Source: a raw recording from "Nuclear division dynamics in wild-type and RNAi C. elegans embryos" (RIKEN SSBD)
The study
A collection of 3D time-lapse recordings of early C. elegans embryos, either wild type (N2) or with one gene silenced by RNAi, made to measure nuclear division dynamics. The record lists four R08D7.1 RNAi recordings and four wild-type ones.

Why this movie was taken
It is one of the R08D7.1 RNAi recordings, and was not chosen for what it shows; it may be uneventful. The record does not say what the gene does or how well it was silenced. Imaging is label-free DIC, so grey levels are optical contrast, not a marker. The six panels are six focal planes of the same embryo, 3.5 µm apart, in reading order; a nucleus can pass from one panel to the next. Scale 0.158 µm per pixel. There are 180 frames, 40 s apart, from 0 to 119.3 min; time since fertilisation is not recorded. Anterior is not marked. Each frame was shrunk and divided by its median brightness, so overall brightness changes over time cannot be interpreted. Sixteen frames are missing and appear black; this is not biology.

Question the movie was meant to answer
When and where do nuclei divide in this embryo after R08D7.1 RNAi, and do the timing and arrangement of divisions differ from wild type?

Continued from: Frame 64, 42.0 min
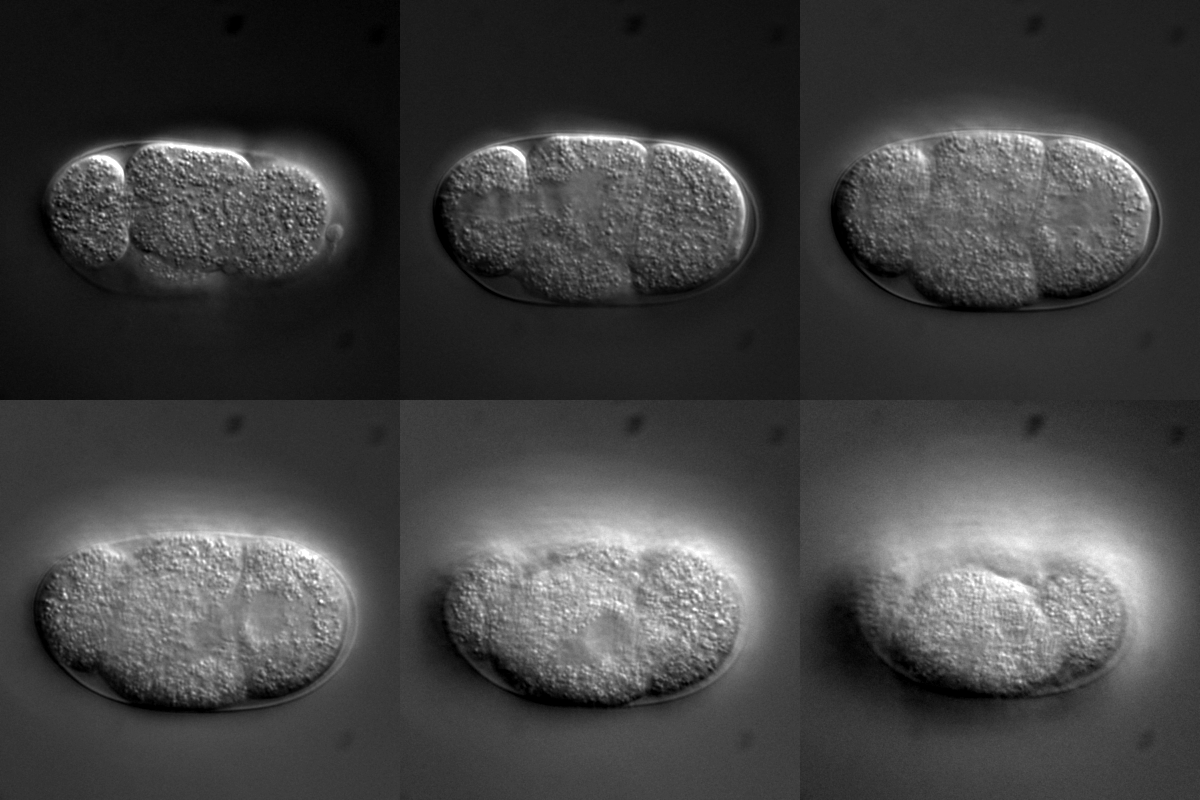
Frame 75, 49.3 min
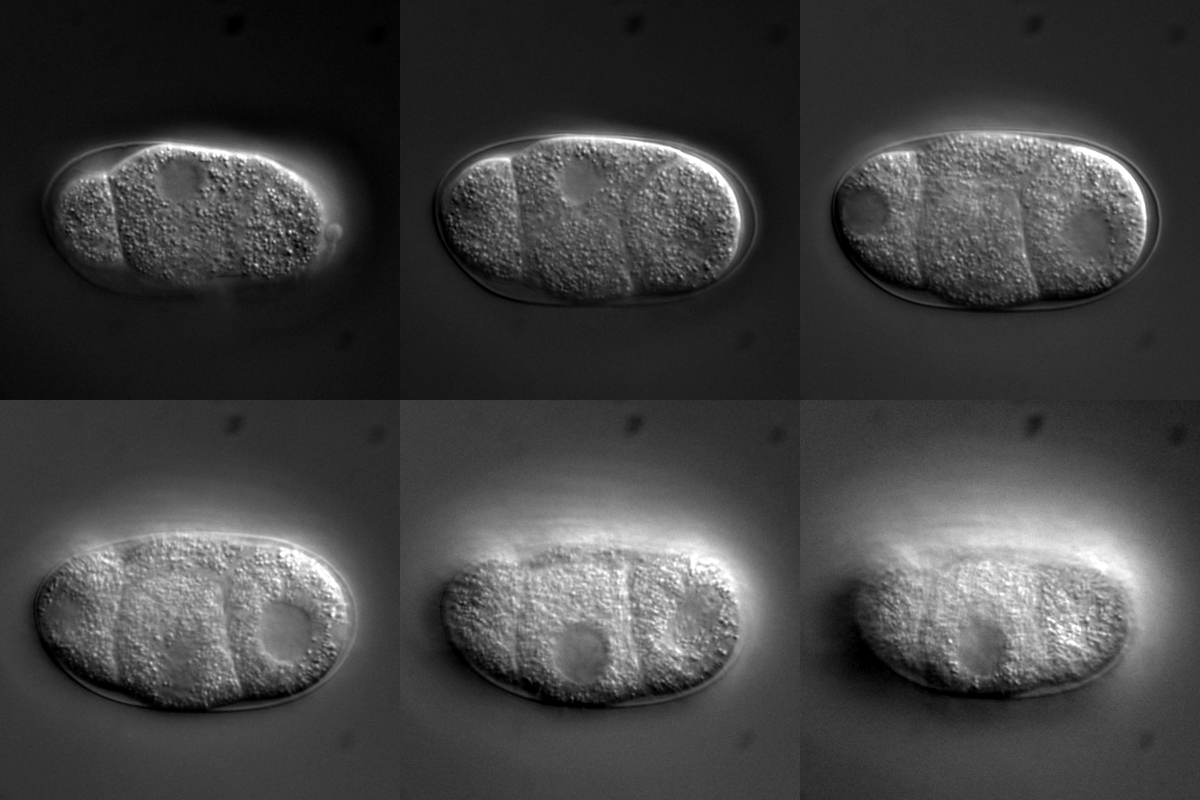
All four cells are in interphase, probably replicating DNA, while settling against one another after division. The irregular clear zones in EMS and P2 have become round nuclei, mostly by about 44.7 to 46.7 min, as expected when envelopes reassemble and import resumes. EMS's nucleus now lies near its outer, presumed ventral side in the two shallowest planes. P2's has moved away from the EMS contact toward the posterior cortex. The older ABa and ABp nuclei have enlarged and keep crisp outlines, so neither has visibly entered mitosis.

The deep clefts between cells have shallowed and the boundaries have straightened, probably because the cortices relaxed after cytokinesis and adhesion spread the contacts. P2 shows a smaller profile in the shallowest plane as EMS broadens beside it. In wild type, P2 uses its contacts to signal to ABp through Notch and to EMS through Wnt; this arrangement would permit both, but signalling is not visible. ABa and ABp should divide next, nearly together, before EMS and then P2.

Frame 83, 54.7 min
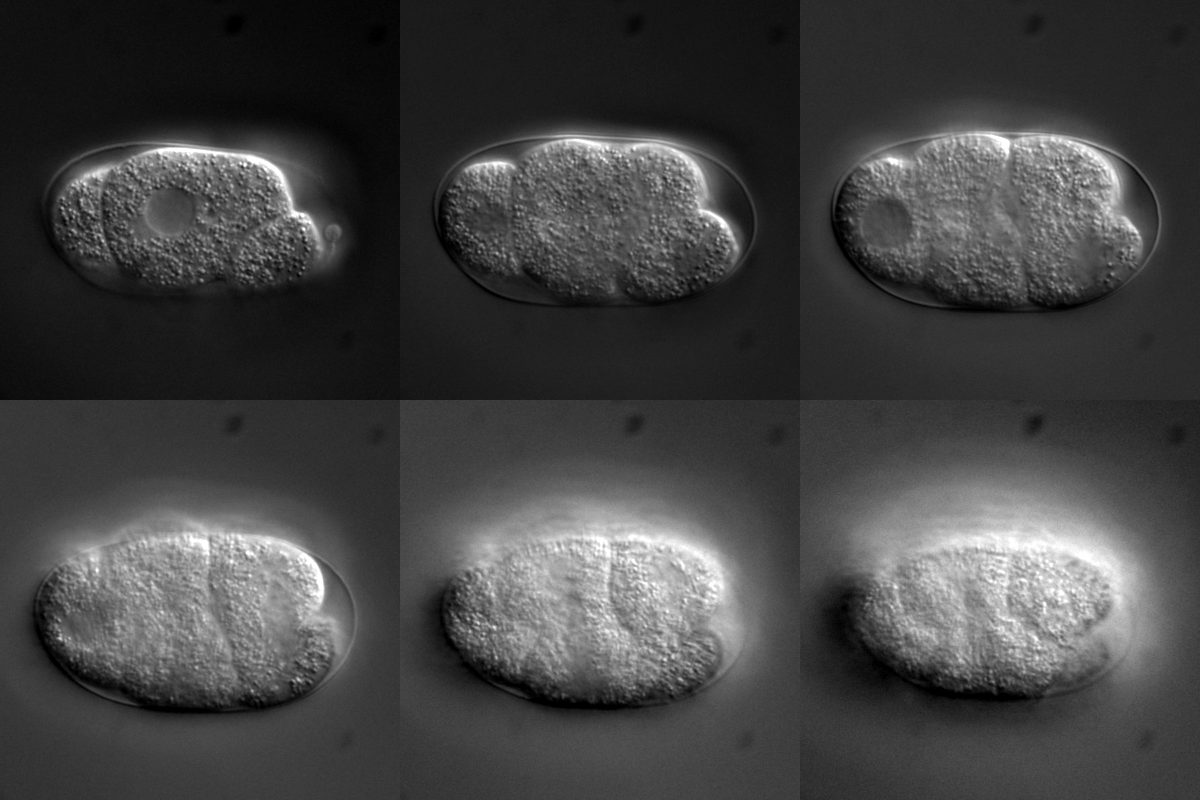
The AB cells have entered mitosis together, ahead of EMS and P2, as in wild type. ABa and ABp lose their crisp nuclear outlines between 50.0 and 52.7 min, so their envelopes probably break down almost synchronously. Anaphase onset probably falls in or just before the unrecorded gap preceding 54.7 min, when ABa is already cleaving.

ABa's furrow cuts in from the anterior pole. One daughter occupies the shallower planes on one flank and the other lies deeper on the opposite flank, the one toward which EMS's nucleus had been displaced. Given the inferred ventral EMS and dorsal ABp, this division is roughly left–right, as expected. ABp has spread and contains a displaced clear zone in the deep planes, so it is probably in anaphase or early cytokinesis too, but its furrow is not convincing.

EMS and P2 still have intact nuclei. EMS's nucleus has moved about 4–5 µm inward from the cortex, probably carried by its centrosomes' microtubules before spindle alignment. No RNAi defect is apparent.

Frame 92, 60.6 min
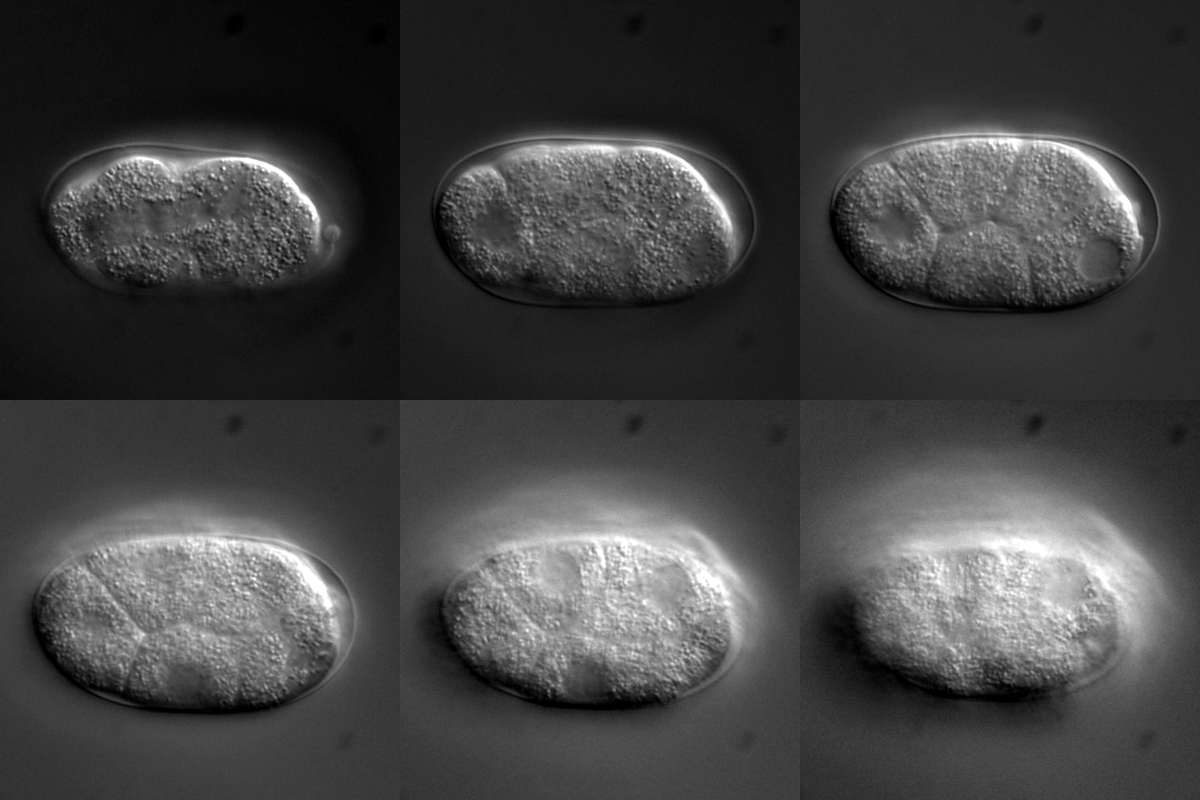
EMS is now cleaving, after both AB cells finished dividing, so the normal AB-before-EMS order holds. By 56.0 min a lengthwise cleft splits the deep AB region, confirming ABp's doubtful furrow as a roughly left–right division like ABa's. Four smooth nuclei now mark the AB granddaughters' return to interphase. The sister on one side lies further anterior in both pairs. In wild type, chiral cortical flows skew these divisions so that left sisters move anteriorly; the same is probable here, but handedness depends on the image orientation.

EMS's nucleus loses its crisp outline around 57.3 min. By 58.7 min its clear zone has stretched along the long axis, as in anaphase, and by 60.6 min indentations on both flanks show furrowing into anterior MS and posterior E. Wnt/Src signals from P2 normally help align this spindle; the axis fits, without showing signalling. EMS's elongation probably pushes its anterior side toward the polar body.

P2 still has a nucleus, now with a blurrier outline, so it may be nearing mitosis.

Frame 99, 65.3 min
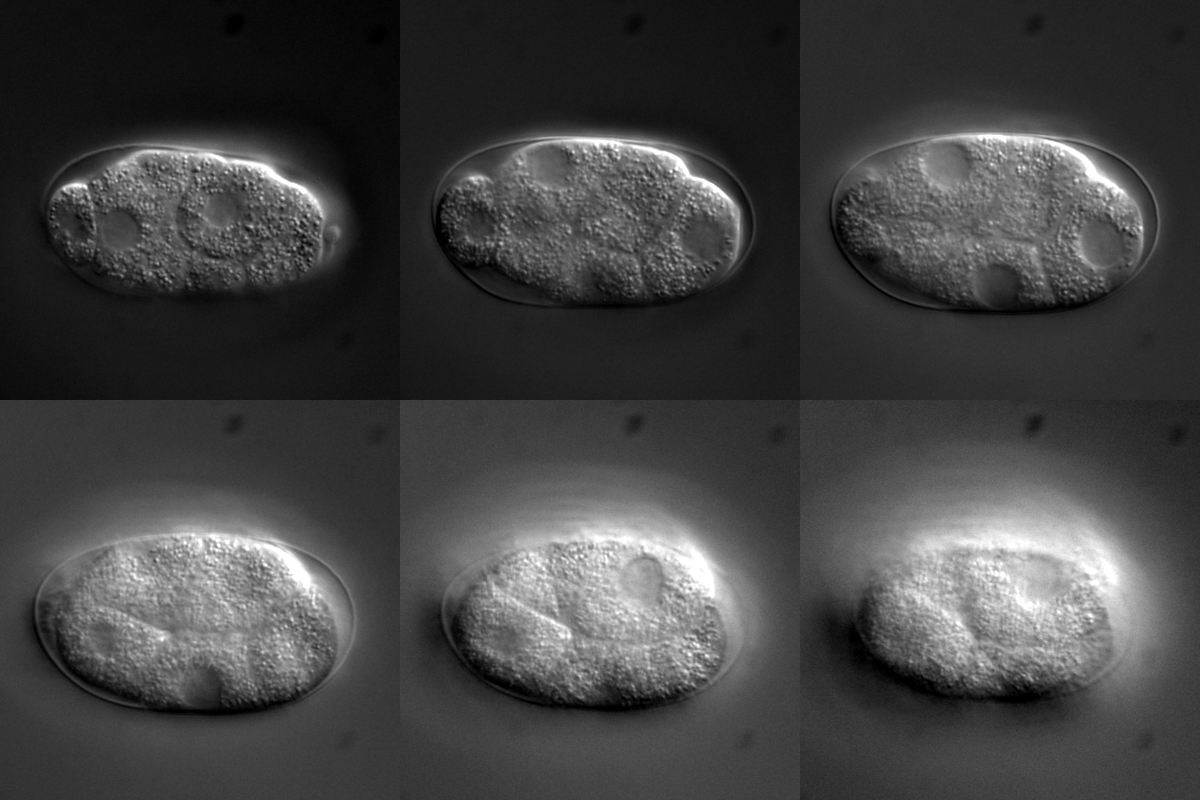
P2 has divided, following EMS as in wild type and bringing the embryo to eight cells. P2 still shows one main clear zone at 62.0 min. By 63.3 min a small cell with its own clear disc lies at the posterior tip in the two shallowest planes, rounding up by 64.0 min, while a larger cell bulges in the deep planes. These are probably P3 and C; the unequal sizes and C's dorsal position fit the normal germline division, with anaphase falling in or near the unrecorded gap. By 65.3 min C has become a wedge pushing forward between its neighbours.

EMS completed cytokinesis, and smooth E and MS nuclei have reformed, showing return to interphase. The four AB nuclei remain in crisp-edged interphase. The posterior AB nuclei also shift shallower, one by roughly 7 µm and the other less, probably because C displaces the ABp daughters, perhaps with some rolling. No RNAi defect is apparent.

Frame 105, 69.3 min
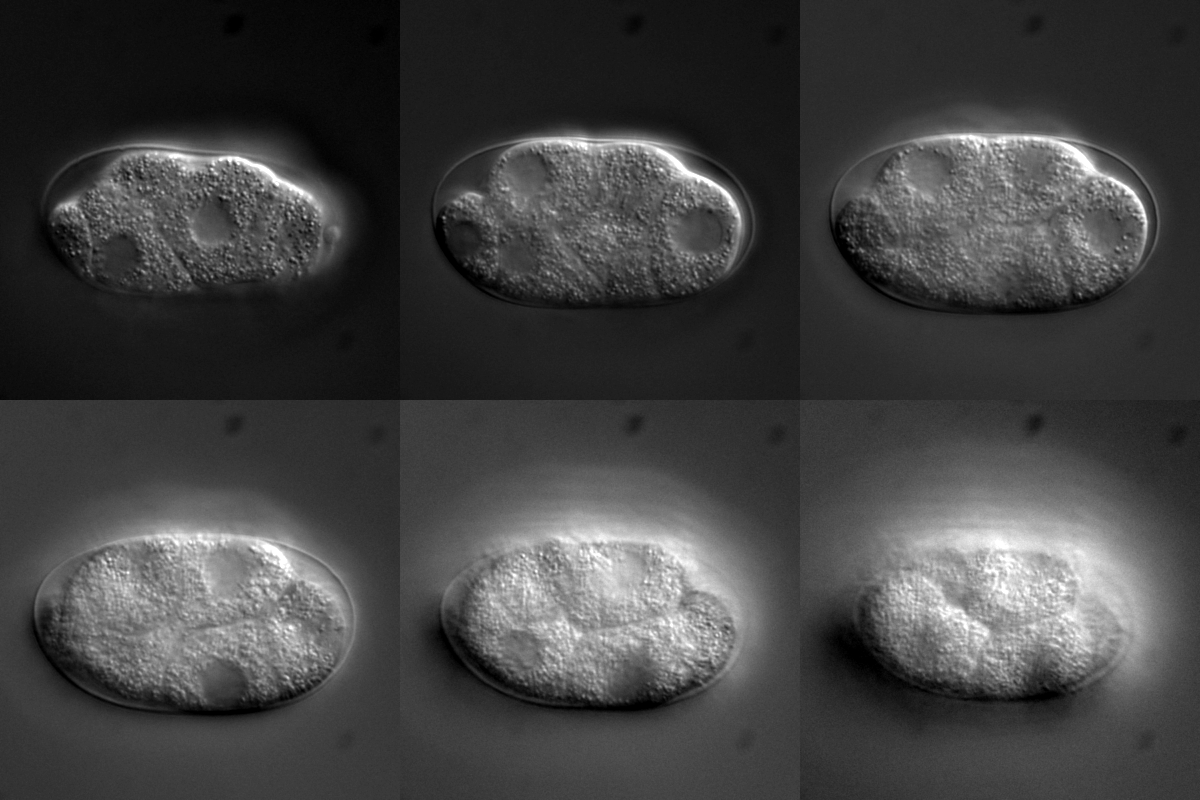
The embryo is still at eight cells. The four AB granddaughters are probably approaching mitosis while the cells rearrange around the long axis. All four AB nuclei remain recognisable as smooth areas, but several have softer edges by 69.3 min, especially the one on the posterior flank and the deeper anterior one. Prophase would fit, about 15 min after the last AB division, although a nucleus crossing between planes can also look blurred. No AB spindle or furrow is evident.

The deeper anterior AB nucleus rises roughly one plane, whereas the AB nucleus on the opposite flank sinks about as far. E's nucleus shifts about 4 µm toward that second flank and settles deeper, from the shallowest plane to between the first and second, and MS's follows by about 2 µm. Together these shifts suggest a partial roll. In wild type, cell-contact changes and chiral cortical flows reposition cells here; the cause is not visible.

C's clear zone has become a rounder nucleus, while MS and P3 stay in interphase. No RNAi defect is apparent.

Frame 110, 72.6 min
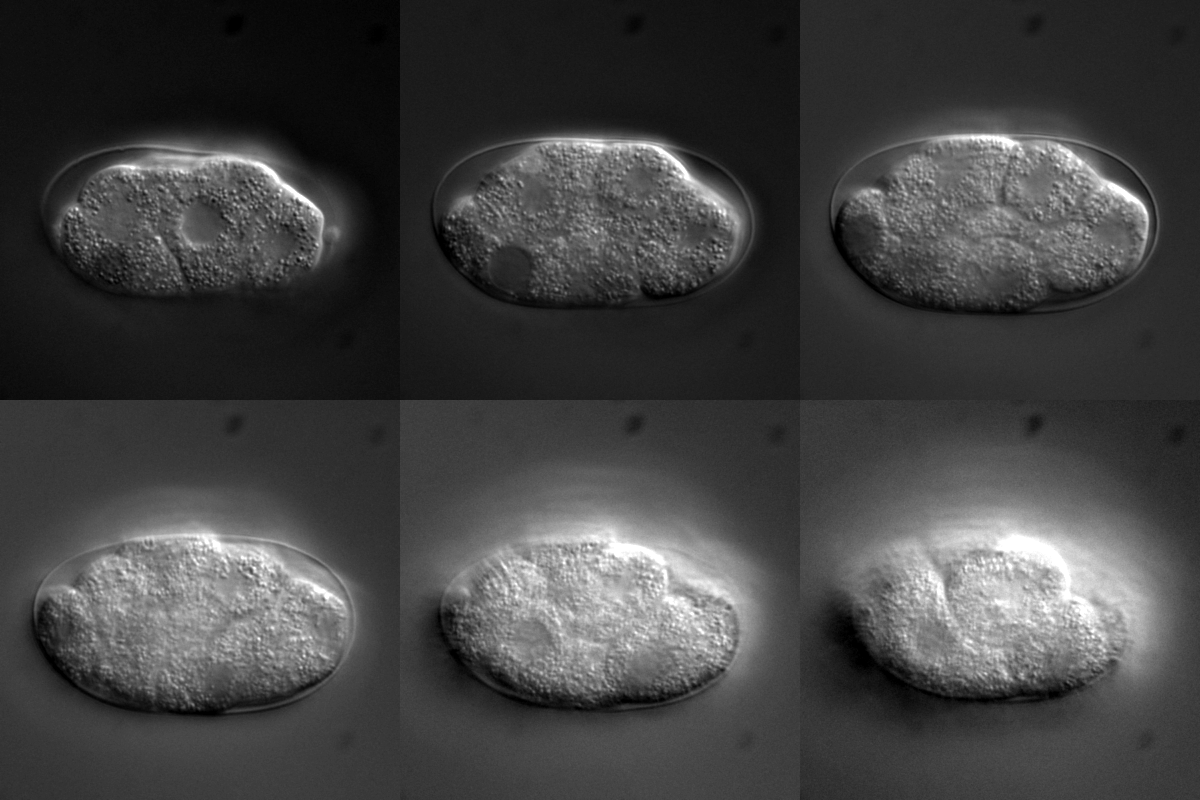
The four AB granddaughters have entered mitosis almost together, ahead of MS, E, C and P3, as in wild type. AB nuclei remain recognisable through about 70.6 min, then the discs largely vanish by 72.0 min, so their envelopes probably break down within about a minute of one another.

By 72.6 min diffuse granule-poor zones have appeared in new places, including both ends of the shallowest plane, beside MS. They probably mark anaphase spindles pushing chromosomes and cytoplasm through depth, although cytokinesis cannot yet be traced. The deep AB cell next to C rounds up and the cleft between them sharpens, consistent with a stiffening mitotic cortex.

E and P3 keep intact interphase nuclei while sinking, P3 by about one plane (3.5 µm) and E by rather less. E was already descending before the AB cells entered mitosis, so the posterior AB cell expanding over them may add to the roll rather than cause the whole movement. MS and C also remain in interphase. AB furrowed near 54 min, so this cycle lasted roughly 18 min, close to the preceding AB interval. No RNAi defect is apparent.

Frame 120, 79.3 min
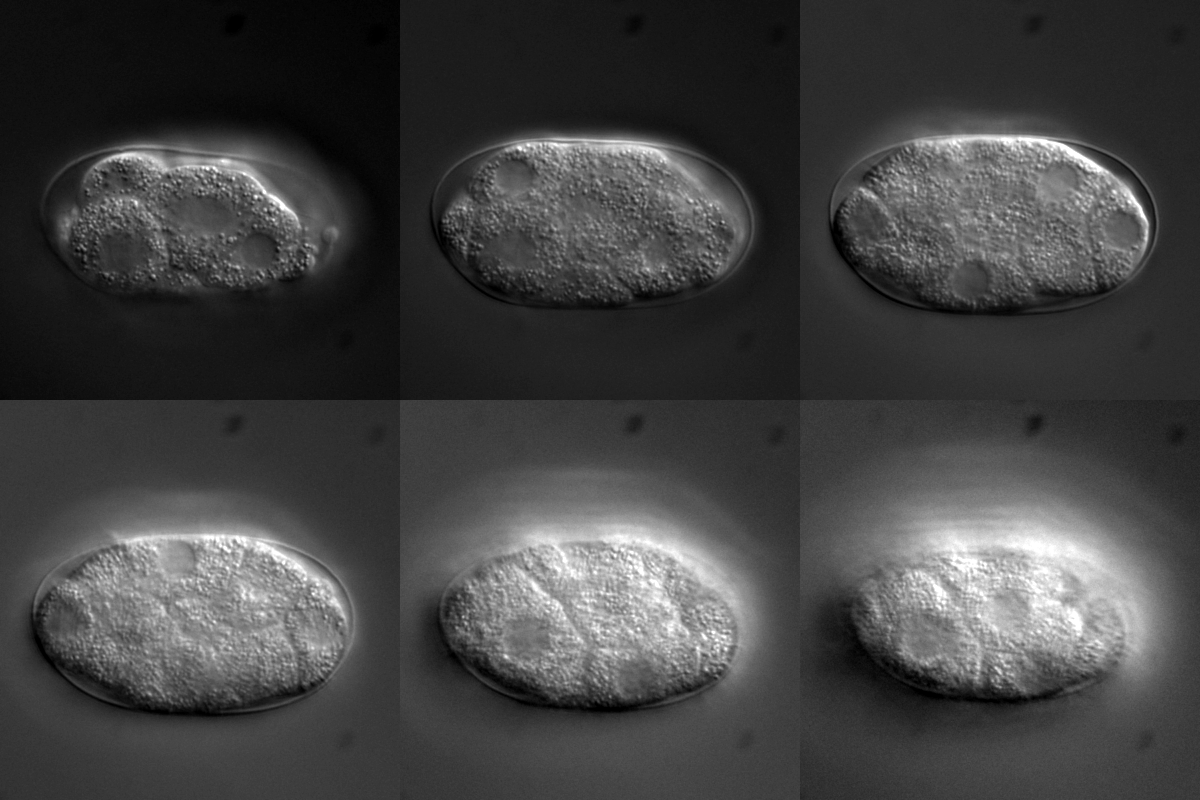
The AB lineage has finished its round, bringing the embryo to twelve cells, and MS has now entered mitosis. Smooth nuclei are re-forming in the AB daughters by 74.6 to 76.0 min, confirming that the diffuse zones at 72.6 min were late mitosis. By 79.3 min eight AB nuclei can be counted across the planes, alongside MS, E, C and P3. The protruding deep AB cells flatten and the notches around them largely fill in by about 77 min, probably as cortical tension falls and contacts spread after cytokinesis.

MS keeps a crisp nucleus through 77.3 min, softens at 78.0 min and is an irregular, elongated clear zone by 79.3 min. Its envelope has therefore probably broken down and its spindle is forming or in anaphase. E's nucleus has risen part of the way back, by about half a plane, and its edge has softened, with granules radiating around it, perhaps as prophase begins. In wild type E divides shortly after MS. C and P3 remain in interphase. The order looks normal, with no apparent RNAi defect.

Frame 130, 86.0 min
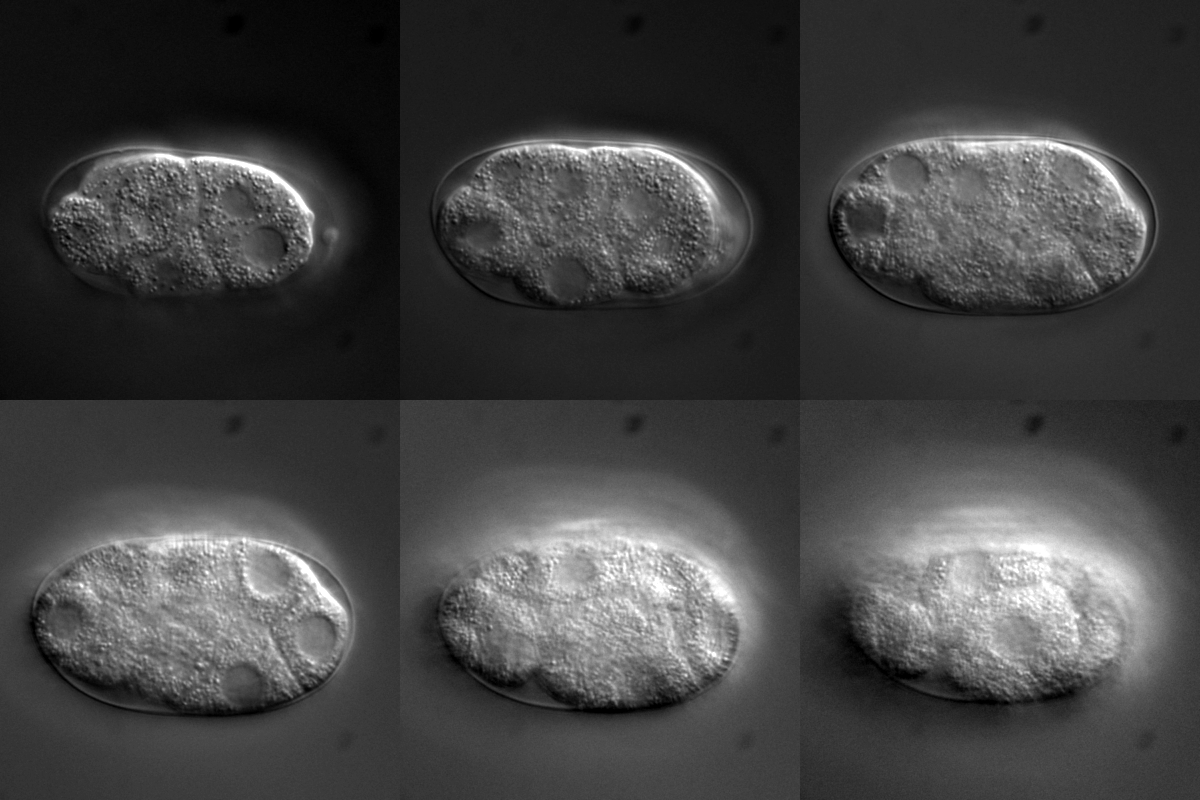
The embryo has carried division on into the MS, E and C lineages, while the eight AB cells stay in interphase. MS's clear zone lengthens and indents at 80.6 to 81.3 min, as in anaphase. E's nucleus flattens, then becomes a stretched zone by 81.3 min, so E follows by about a minute, as in wild type. By 83.3 min four smooth nuclei are re-forming among the shallow cells, two in the middle and anterior that are probably MS's daughters and two posterior that are probably E's; cytokinesis itself falls largely in the unrecorded gap. This gives about fourteen cells.

C's large nucleus persists through 81.3 min, is a fuzzy zone at 83.3 min and an elongated one by 84.0 min. The diffuse clear zone and a new notch on that deep flank at 86.0 min suggest late mitosis or furrowing.

P3 keeps a crisp nucleus. It dips about one plane as MS and E divide and is back near its earlier depth by 86.0 min, probably displaced by its neighbours. Its longer cycle fits the germline. The AB, MS, E, C order remains normal, with no apparent RNAi defect.

